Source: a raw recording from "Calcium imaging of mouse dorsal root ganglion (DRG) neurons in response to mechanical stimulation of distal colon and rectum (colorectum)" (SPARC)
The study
The authors characterise how colorectal sensory neurons respond to mechanical and chemical stimuli and map where they lie across thoracolumbar and lumbosacral DRG. Ganglia stay connected to the colorectum ex vivo in warm Krebs solution.

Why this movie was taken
It is one of many recordings, by ganglion and stimulus, and was not chosen for what it shows. T12 DRG, male mouse 20200321, 23 weeks, zymosan group. VGLUT2 sensory neurons express GCaMP6f (brighter when calcium rises); only a small share of a ganglion's neurons serve the colon. The file name indicates mucosal shear (fluid flow along the colorectal lining; 20-30 ml/min in the record); onset times are not recorded. Widefield. Top: fluorescence as deposited, reduced in size. Bottom: same field, aligned, each spot's rise over baseline relative to its surroundings (black none, white 4%), lightly smoothed in space and time; it hides whole-field changes, and focus shifts, movement or drifting debris can light it up. Rings or crescents there during tissue shifts are probably dust. 175 frames, one in 12 of 2100, over about 35 s (timed from this mouse's other recordings); brief events can be missed. Scale unknown. "Lyr2" is unexplained, possibly a focal layer.

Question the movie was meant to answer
Do any neurons in this ganglion change calcium during colorectal mucosal shear, and if so which and when?

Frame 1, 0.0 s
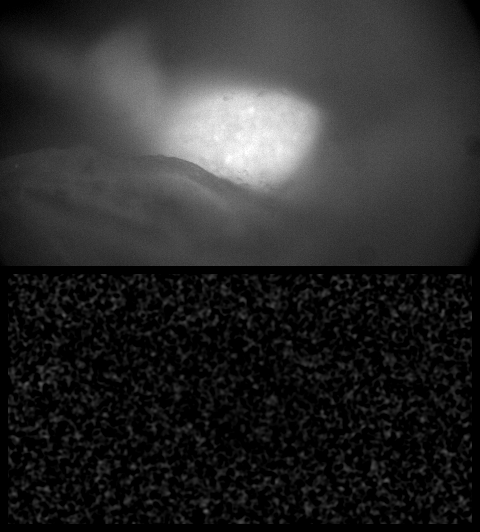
The T12 ganglion holds the cell bodies of spinal sensory neurons, and at this moment none shows a calcium rise that stands out. Each neuron is pseudounipolar, with one axon branch running to the periphery and the other to the spinal cord. Colonic afferents at this level are known to travel mainly in the splanchnic nerves and make up only a small share of the ganglion. When fluid shears the mucosa, mechanosensitive endings may depolarise, directly or through signals from the epithelium. Spikes that invade the soma open voltage-gated calcium channels, and GCaMP6f reports the calcium entry. The experiment asks which somata do this; zymosan, an inflammatory agent, might have sensitised them.

The ganglion glows as a compact oval because many VGLUT2 neurons carry resting GCaMP6f fluorescence. Slightly brighter, rounded patches within it are probably individual somata or clusters, and differ in reporter level or depth rather than necessarily in activity. The dimmer band leaving one end is probably root or nerve, and tissue borders the ganglion's lower edge. In the rise-over-baseline map, the ganglion shows only the fine speckle seen outside it, so this is noise. Whether flow has begun is unknown.

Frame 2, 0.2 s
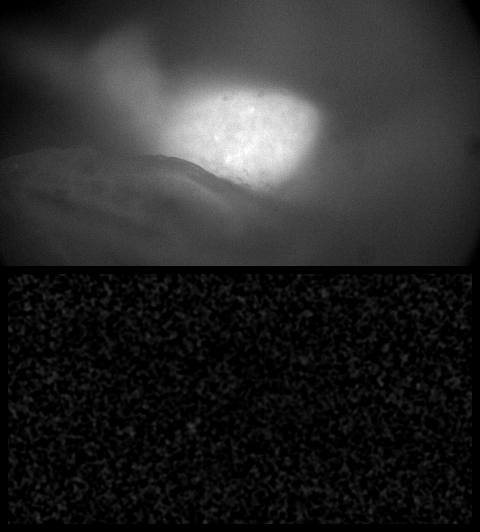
The ganglion's neurons stay quiet over this first 0.2 s: no soma shows a calcium rise that stands out from noise. GCaMP6f usually brightens within tens to a few hundred milliseconds of a spike burst, so a strongly firing soma near the focal plane could already have begun to show. The brighter rounded patches in the ganglion keep their places and relative brightness, which fits standing differences in reporter level or depth better than activity.

A faint smudge where the ganglion meets the bordering tissue barely exceeds the speckle, and slight tissue movement could produce it, so I would not call it a responding neuron. The speckle is weaker across the whole field, outside the ganglion too, so that is noise rather than falling calcium. This silence could mean that flow has not started, or that few of the neurons in view serve the colon; it does not yet show insensitivity to shear.

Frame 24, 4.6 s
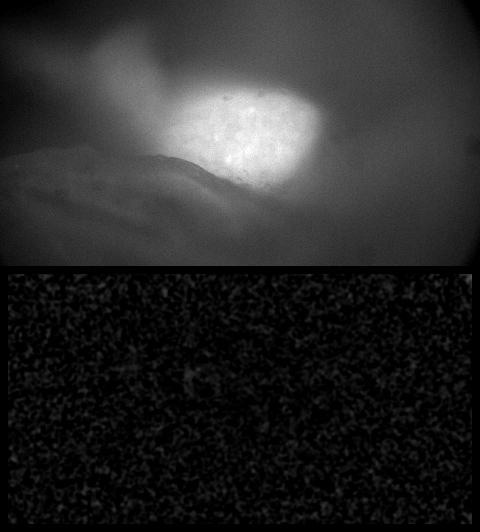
Two deep-lying neurons may be starting to raise their calcium by 4.6 s, but the signals are too weak to call. The clearer one is a faint, broad patch just inside the ganglion on the side where the presumed root or nerve leaves; it has been climbing since about 4.0 s and has reached roughly 0.6%. A second, fainter patch is rising with it along the upper margin. Scattering would spread the light of a soma below the focal plane into broad, weak patches like these, and resting light from the neurons above would dilute it.

Neither the ganglion nor the bordering tissue shifts or blurs measurably as they appear, so movement is not a ready explanation. A smooth decay would favour calcium, as pumps and exchangers clear it. The earlier smudge at the tissue border has faded without developing. The other visible somata have been silent for several seconds, so strong spontaneous firing among them is unlikely even in this zymosan-group animal, although with flow onset unknown this may simply be baseline.

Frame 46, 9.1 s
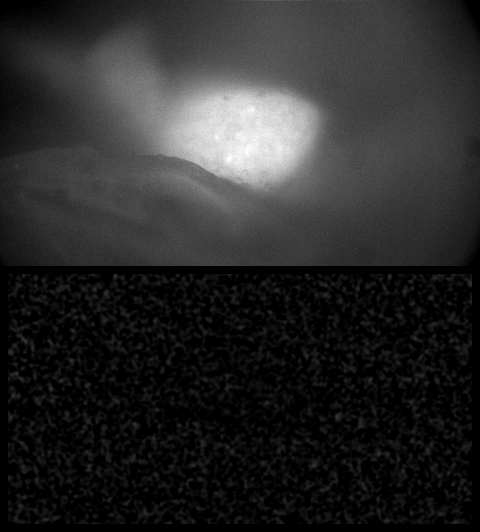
The two faint patches complete a small rise and fall, which suggests a brief calcium episode in two deep neurons, while the rest of the ganglion stays quiet to 9.1 s. The patch near the root or nerve side peaks at about 0.6% near 5 s and is gone by 6.0 s; the one on the upper margin peaks at about 0.7% slightly later and fades by about 7 s. A smooth rise and decay over one to three seconds is what a short run of spikes would give, and the tissue neither shifts nor blurs during it. Both signals are so small that I hold this loosely, and neither place has been seen to fire twice.

The silence elsewhere carries some weight, because the speckle is finer and dimmer over the bright ganglion than around it, as expected where more photons make the fractional noise smaller. A strong rise in a superficial soma should show, but a few spikes or a deeper colonic afferent could still be missed. With flow onset unknown, none of this can be tied to shear.

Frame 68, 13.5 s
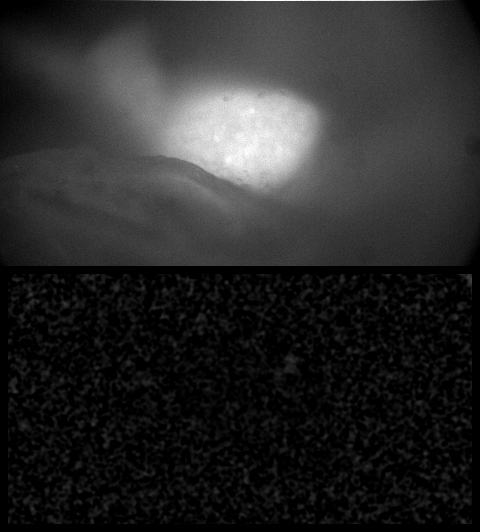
One neuron near the ganglion's upper margin, toward the end away from the presumed root or nerve, has probably begun to fire. A faint, diffuse patch rises from about 12.5 s, reaches roughly 1% by 13.1 s and holds there at 13.5 s, staying in one place as independent speckle would not.

A steady level this soon after onset suggests repeated spiking, with calcium entry roughly matching clearance. The patch is broad for a soma in focus, so the cell probably lies below the focal plane, where scattering spreads its light and the resting fluorescence of neurons above dilutes its rise. Movement is a weak alternative: the margin does not measurably shift or blur as the patch appears, and a displaced edge should brighten along its length, with darkening beside it, and not as one rounded patch. The other visible somata remain quiet, so the response is local and weak, and flow onset is unknown.

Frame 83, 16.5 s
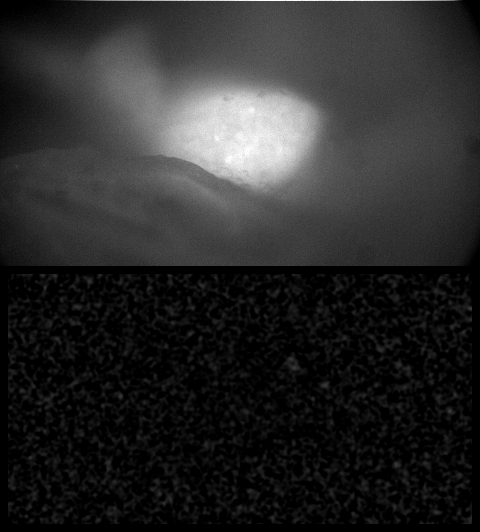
The neuron near the upper margin has now kept its calcium up for about 4 s, so it is probably firing steadily and not in a single burst. Its patch stays fixed at roughly 1%, slightly highest between 14.7 and 15.7 s. In similar ganglia GCaMP6f resolves single spikes up to 4 Hz, and at 8 Hz they merge into a raised level (PMC6513768), so a plateau fits repetitive firing but does not give its rate. The margin stays still and equally sharp, which makes tissue displacement an unlikely cause.

The same spot in another shear recording of this ganglion, labelled as a different layer, rises by a similar amount for nearly 6 s, which supports a real cell. A second, smaller source at the ganglion's far tip brightens weakly from about 15.7 to 16.5 s, also above the speckle, and may be another neuron firing briefly. Somata in the ganglion's interior remain quiet, and without a flow time neither signal can be assigned to shear.

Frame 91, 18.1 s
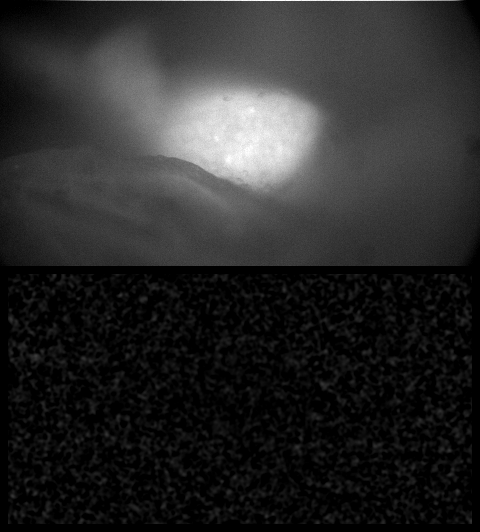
The neuron near the upper margin stops firing, and its calcium returns almost to baseline by 18.1 s, ending an episode of about 5 s. The plateau lasts until about 17.5 s, then falls by more than half over the next 0.6 s, leaving only a small remainder. A soma that stops spiking would fade like this as pumps and exchangers clear calcium and GCaMP6f releases it, and the margin stays still and in the same focus while it happens.

The smaller source at the far tip goes quiet by 16.7 s, then a spot reappears at the same place at 18.1 s. Its return to one position makes an intermittently firing neuron more likely than noise. It lies clearly apart from the first neuron, so the two are probably separate cells. The interior somata stay quiet, and no flow time is available to tie either cell to shear.

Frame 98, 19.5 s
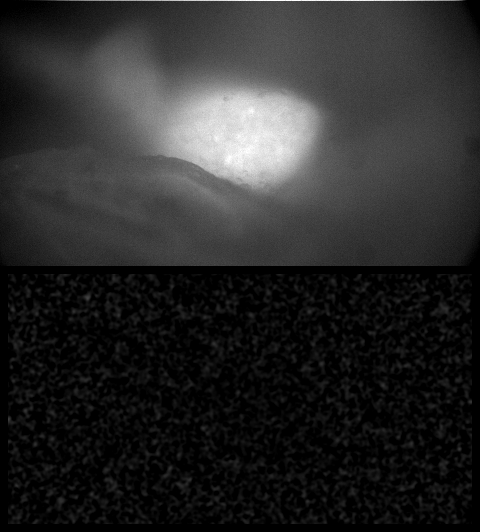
A small neuron-like source at the ganglion's far tip is probably firing in short, weak episodes, while the neuron near the upper margin stays silent. The tip spot is above the speckle from 18.1 to 19.1 s, strongest near 18.7 to 18.9 s, and drops at 19.5 s. It sits where the brief episode of 15.7 to 16.5 s occurred, some way from the first neuron, so it is not a remnant of that cell's decay.

A rise of only 1 to 2% fits a few spikes in a soma at the edge of focus. Movement is less likely, because the tip does not shift or blur measurably. The same spot also brightens as a compact, round, soma-sized source in other recordings of this ganglion, under shear and under probable distension, which supports a real cell that fires intermittently. Interior somata show no calcium rise.

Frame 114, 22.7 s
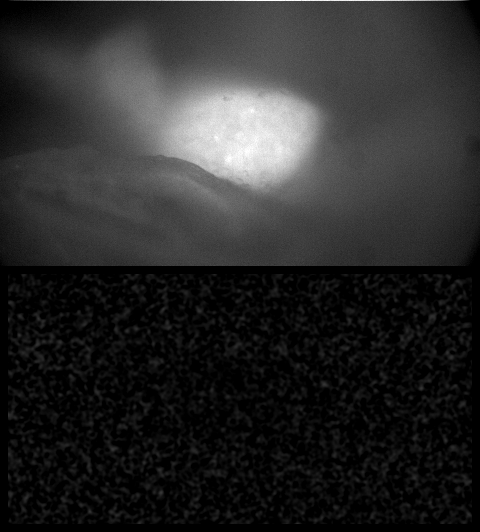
The neuron at the ganglion's far tip fires weakly again just after 19.5 s, while the rest of the visible ganglion stays quiet to 22.7 s. Its spot rises at 19.7 s, is clearest at 19.9 s and fades after 20.1 s. A fainter rise at 22.5 to 22.7 s, in the same position, barely exceeds the flecks outside the ganglion and could be a spike or two, or noise. Episodes lasting under a second and separated by silences suggest sparse bursts instead of tonic firing.

The neuron near the upper margin does not fire again, so its earlier 5 s episode remains a single event here. The brighter rounded patches inside keep their places and relative brightness, as expected of standing differences in reporter level or depth. If mucosal flow is already running, few neurons in view are firing strongly; if it has not begun, the tip neuron's activity is spontaneous.

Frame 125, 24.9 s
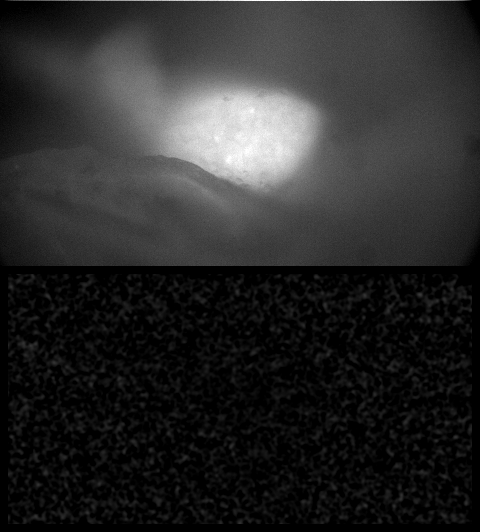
No neuron shows a strong calcium rise from 22.7 to 24.9 s, and the far-tip neuron is at most weakly active. Its fleck is gone at 23.1 s, comes back faintly from 23.7 to 24.1 s in the same place, and then disappears. Each return is near noise, but the repetition at one position fits a cell producing occasional spikes better than random speckle, which would scatter.

The neuron near the upper margin has been silent for more than 6 s, longer than its own episode lasted, so whatever drove it has stopped or the cell has adapted. The brighter rounded patches inside the ganglion look unchanged, and the speckle over it is no stronger than outside. Any firing elsewhere among the visible somata is absent or too sparse to detect, and flow may not yet have begun.

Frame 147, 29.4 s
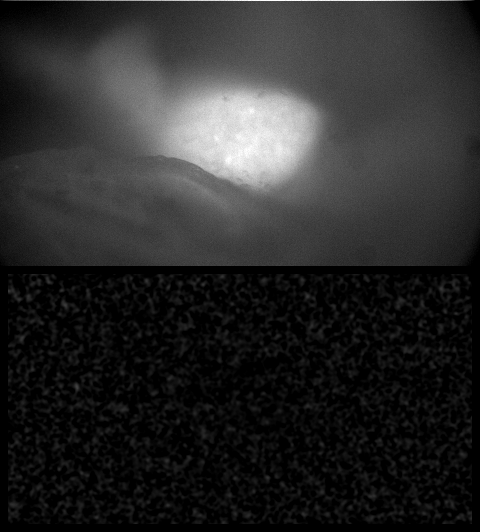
The ganglion's neurons stay quiet from 24.9 to 29.4 s: no soma brightens above the speckle, which remains finer and dimmer over the ganglion than around it. The far-tip neuron also falls silent, with no detectable episode for about 5 s, after several weak ones between 15.7 and 24.1 s. The neuron near the upper margin has now been quiet for about 11 s.

Sustained firing in a superficial soma would hold calcium up long enough to show in several of the sampled frames, whereas a few isolated spikes could still go undetected. The ganglion stays in the same focus and place, so the silence is not explained by losing the cells from view. With flow onset unknown, this is either baseline or a pause in whatever excited the earlier cells.

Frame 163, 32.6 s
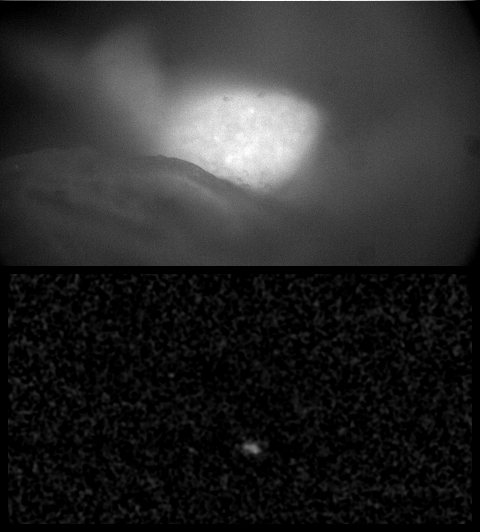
One neuron, or two neighbouring ones, at the ganglion's lower margin has probably begun to fire by 32.6 s, giving the strongest calcium rise so far. The region is silent at 31.6 s, up about 1.5% at 32.0 s and about 2.5% at 32.6 s. A run of spikes would load a soma like this, as calcium enters through voltage-gated channels faster than it is cleared; a single spike should peak sooner. The rise is small for GCaMP6f, but resting light from neighbouring neurons would dilute it.

The source lies across the ganglion from the earlier candidates, about half its length away, so it is a different cell. It is elongated and wider than one small soma in focus, which suggests a pair or a cell below the focal plane. It sits near dark specks at the tissue border, but the border does not measurably shift or blur, and no strip beside the spot darkens to match, so movement is unlikely. Other somata remain quiet, and without an onset time I cannot attribute this to shear.

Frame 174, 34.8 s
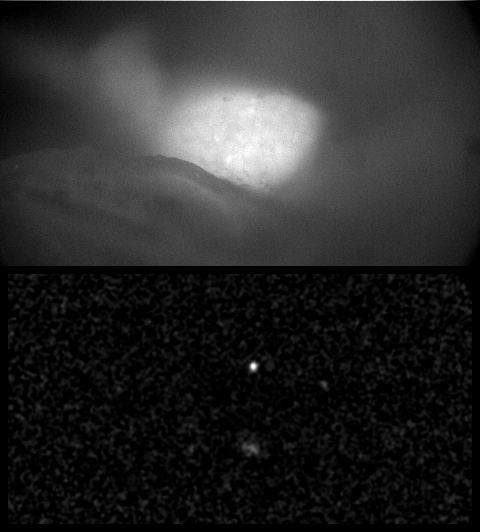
A second strong neuron begins to fire: a compact, round, soma-sized spot appears near the upper margin, directly across the ganglion from the lower-margin source. It may flicker at 33.2 s, is clear at 33.8 s and accelerates to about 5% by 34.8 s. Such a rise suggests a spike train, with each spike opening voltage-gated channels and calcium entering faster than pumps and exchangers remove it. The spot is fixed and the tissue steady. The same place brightens and decays within about 1.5 s in a distension recording of this ganglion, which supports a real cell.

The lower-margin source peaks at 3 to 4% between about 32.8 and 33.8 s, then falls smoothly to about 2% by 34.8 s without moving. That is the decay expected as firing slows and calcium is cleared, so it now ranks as a probable calcium response too. The far-tip neuron starts to brighten again from 34.4 s. Three sources active within 3 s suggest a shared drive, but without a flow time shear cannot be named as the cause.

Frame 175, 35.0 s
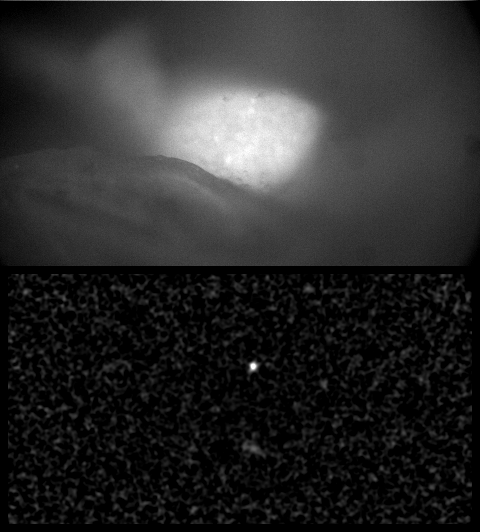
The neuron near the upper margin is probably still firing as the recording ends, because its calcium is still climbing. Its spot stays round and fixed, and its rise goes from about 5% at 34.8 s to about 6% at 35.0 s, with a small bright point now visible in the fluorescence itself. Its decay therefore falls outside the recording.

The lower-margin source has dropped to about half its peak and keeps its position; its ragged outline is no more than noise on a fading signal, so I read it as calcium being cleared. The far-tip neuron holds a rise of about 2%, although the stronger speckle partly hides it. That speckle is stronger across the whole field, so it is noise rather than wider activation.

The movie closes with one strongly active neuron, one lower-margin source recovering and one weakly active neuron. Without a flow time they could be shear-responsive colonic afferents or spontaneously firing cells.

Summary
The T12 ganglion houses somata of spinal sensory neurons, a few of which serve the colon. When an afferent fires, spikes that invade its soma can open calcium channels, and GCaMP6f brightens as calcium enters. Most visible neurons stayed silent for all 35 s, but four sources probably showed calcium responses. A deep-looking cell near the upper margin, toward the far end, rose by about 1% from 12.5 s, held a plateau until about 17.5 s and recovered within about a second. A small cell at the far tip gave weak, short episodes between 15.7 and 24.1 s and again from 34.4 s. A lower-margin source, one cell or two neighbours, rose from 32.0 s to nearly 4% and had fallen to about half by 35.0 s. A compact, round cell near the upper margin, midway along, was clearly active from 33.8 s and still climbing at about 6% at the end. Two fainter, broad patches rose and fell together between about 4 and 7 s and remain unconfirmed. The ganglion stayed in focus and crept by far less than a soma's width, so movement explains none of the four well.

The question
The movie shows neurons changing calcium during a recording labelled mucosal shear, but not that shear caused it. The best evidence is the upper-margin cell at 34.4 to 35.0 s and the lower-margin source at 32.0 to 35.0 s, whose smooth rise and decay at a fixed place look like calcium. The far-end cell at 12.5 to 17.5 s is weaker but sustained. Other recordings of this ganglion support three of the four: the far-end cell gave a similar plateau in a second shear recording, the tip cell fired in that recording and in a probable distension, and the upper-margin cell fired in another probable distension. The lower-margin source was seen only here. Flow onset is unknown and no cell was identified as colonic, so spontaneous firing is possible. Weak, brief or deep responses could have been missed.

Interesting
1. The far-end cell held a rise of about 1% for 5 to 6 s in both shear recordings of this ganglion and showed none in two probable distension recordings. Afferents that respond to luminal shear but not distension are classed as mucosal (PMC6513768), and such afferents run in the splanchnic pathway (PMC6288476), so this cell is a candidate. I am moderately confident that it is a neuron and unsure of its class, as there are only two trials of each stimulus, at differently labelled layers. Repeated, timed shear and distension at one focal plane would test it.

2. The lower-margin source, the upper-margin cell and the tip cell became active within about 3 s of one another, after a quiet stretch of nearly 8 s. A start or change in flow, or a colonic contraction, could excite several afferents together; chance is also possible. Recording colonic pressure and flow alongside, then repeating with smooth muscle relaxed, would separate these.

3. The strongest cell did not stand out at rest: its bright point emerged beside a standing bright patch, not on it. Resting brightness may therefore be a poor guide to which neurons respond. Mapping resting intensity against responses across recordings would test it.

